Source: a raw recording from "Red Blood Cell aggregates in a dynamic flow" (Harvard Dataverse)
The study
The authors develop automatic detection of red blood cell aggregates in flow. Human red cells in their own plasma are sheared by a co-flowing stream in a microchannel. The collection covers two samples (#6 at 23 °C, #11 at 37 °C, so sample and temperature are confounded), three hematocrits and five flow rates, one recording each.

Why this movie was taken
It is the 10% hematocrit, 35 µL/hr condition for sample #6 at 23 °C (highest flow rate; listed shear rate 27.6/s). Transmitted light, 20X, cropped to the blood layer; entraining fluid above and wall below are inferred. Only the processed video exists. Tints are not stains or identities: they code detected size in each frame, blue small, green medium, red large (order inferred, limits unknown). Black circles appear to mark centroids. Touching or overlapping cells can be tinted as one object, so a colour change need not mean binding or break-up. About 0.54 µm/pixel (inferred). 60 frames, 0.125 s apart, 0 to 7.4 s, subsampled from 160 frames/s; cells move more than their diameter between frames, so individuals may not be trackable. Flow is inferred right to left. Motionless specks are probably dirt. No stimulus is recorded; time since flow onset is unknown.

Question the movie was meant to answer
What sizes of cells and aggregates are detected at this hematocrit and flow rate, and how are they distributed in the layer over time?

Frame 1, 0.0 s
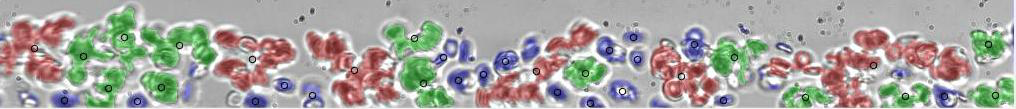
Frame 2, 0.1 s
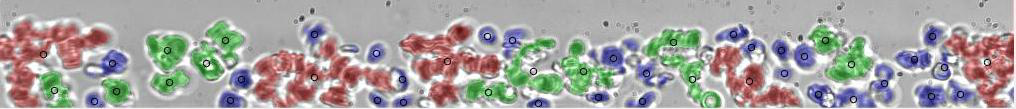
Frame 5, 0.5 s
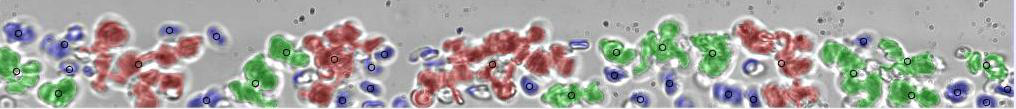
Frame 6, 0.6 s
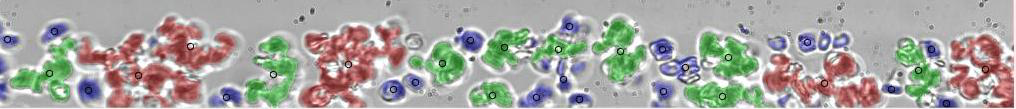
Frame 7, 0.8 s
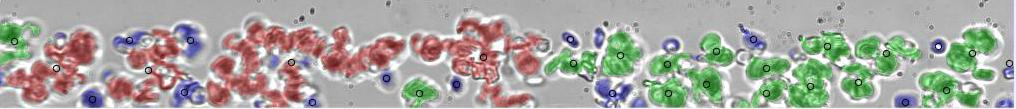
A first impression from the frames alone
Large groups are detected more often in the downstream half of the view. Seen: counting centroid marks of large groups by hand over the 44 frames on the contact sheets gives about 100 downstream of mid-view and about 65 upstream. Some moments are extreme: at 0.8, 2.9, 3.0, 3.3, 4.0, 4.4 and 6.8 s all or nearly all large groups lie downstream, although 1.0 s shows the reverse. The notes describe single instances, not a net bias. Known: red cell aggregation in plasma develops over seconds, and shear supplies collisions. Inference: the layer may still be aggregating as it crosses the view, for example recovering from stronger shear upstream, so distance would act as a clock for kinetics. The main rival is optical. Cells downstream seem to carry softer, broader halos, and a tilted focal plane could fuse neighbours. Frames are also correlated, because the same blood crosses the view over roughly a second.

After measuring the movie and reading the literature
Downstream excess of large clusters probably detection bias
In this movie the software marks more large red-cell clusters on the downstream side, but the evidence points mainly to uneven detection across the view, helped by blood thinning out during the recording, rather than to cells sticking together as they flow; the exact optical cause is untested.

Red cells in plasma stick together at low shear. If clusters were still forming as blood crossed this half-millimetre view, large ones would be commoner downstream. The reader counted such a bias by hand.

The bias is there in this movie. Large-tinted area is 11.5% of the downstream half and 7.8% of the upstream half; 38 of 60 frames favour downstream and the difference survives block resampling. Large objects number 124 against 88. Only about three to seven blood passages are recorded.

The tests that would settle the cause cannot be run: there is no raw video, no non-aggregating blood and no refocused or rotated field. The main available test gave a mixed answer. When whole objects were found by one rule and compared at equal size, the authors' detector labelled more of them large downstream: red share 0.296 in 258 objects against 0.183 in 229 upstream, difference 0.113 at matched area (0.076-0.147). That is a labelling difference, not a difference in outer size. It appeared in one of two versions in the 10 µL/hr movie, and failed to appear in the two slow movies, where the tint-free version reversed. So I claim it for this movie only.

By the same rule the total area in large objects is nearly equal, 0.236 and 0.227, with a small downstream excess at strict settings. Following blood with a six-frame delay shows no growth in that measure, although the tint bias itself falls only from 0.037 to 0.026.

Sharpness falls downstream in all four movies measured and weakly in isolated cells here, which makes uneven focus or light the likeliest cause. This is inference. Blurring the image did not reproduce the merging, and the regression in which sharpness replaces position is partly circular, since large-tinted objects are blurrier everywhere.

Two real effects add to the bias: blood thins during the recording, and the layer reaches higher downstream.

Among four other movies, one repeats the bias, one is saturated and two reverse it; the slow ones hold about one passage.

The processing of the raw data could have produced this result: tint is a size class with unknown limits, cells overlap in projection, the crop may be rotated, and frames are a subsample. My own masks share part of this; without tint the bias reverses, so no neutral measure exists and modest real growth or tightening cannot be excluded.

The group's related paper mentions incomplete detection from non-uniform light and overlap. Aggregation rising with downstream distance is reported in another device (PMC13604559).

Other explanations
1. Aggregation still progressing across the view (about 10%). For: the tint bias survives resampling and the transit lag; small residual excess in strict settings. Against: no growth in lagged segmentation, reversed sign in 2 of 4 other movies, no consistent growth in four followed windows of 5H_Q5. The null rests on masks that may be biased against downstream.
2. Blood supply thinning with time (real, contributory). For: red area halves and coverage falls 0.383 to 0.311; 6-frame lag removes about 30% of the tint bias. Against: 0.026 remains.
3. Thicker layer downstream or rotated crop (contributory). For: top edge at row 44.1 downstream, 53.5 upstream, upper-layer features move up 3 px per step, coverage about 4% higher downstream. With coverage and time in the model, the position slope falls from -0.0154 to -0.0079 per quarter, so about half remains.
4. Chance from about 3-7 passages (about 10% as main cause): interval excludes zero but blocks range from -0.009 to 0.068.
5. Real difference in packing within clusters, tighter downstream, labelled correctly by the detector (about 10%). For: equal-sized objects carry less untinted material downstream. Against: sharpness also changes in isolated cells of this movie.

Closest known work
Nearest for the kinetic idea: PMC13604559 (opened, passages read), Kim and Kang 2026: disaggregated cells enter low-shear side chambers and an aggregation index rises with downstream distance and residence time, maximum at 1.68 mm. Same idea as distance acting as a clock; differs in dextran, scale, index and device.
Nearest for the fault: PMC6053157 (opened, passages read): same group and kind of recording; admits incomplete detection from non-uniform light, overlap and local hematocrit variation. Left as new: only the numbers for this movie's left-right bias.
PMC5355999 (opened, passages read): aggregate sizes in a T-bifurcation, slightly larger in daughter branches; corrects uneven illumination and warns of overlap.
PMC4545193: tried, not available.

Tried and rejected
Per-frame tile matching for velocity in main failed; averaged correlation by depth worked (a check gave no output). Centroid-mark counter over-detected, discarded. Static dirt as focus reference uninformative. Area of compact single cells shows no trend with position, so inflation of single-cell area is not the mechanism. Artificial blur reduced rather than increased merging. Sharpness regression demoted because red and green objects differ in sharpness at the same position. Following four windows in 5H_Q5: no consistent growth. Labelling test in 15H_Q5 with the tint mask is useless, 27 and 4 objects. A check was a syntax error, rerun as 37.

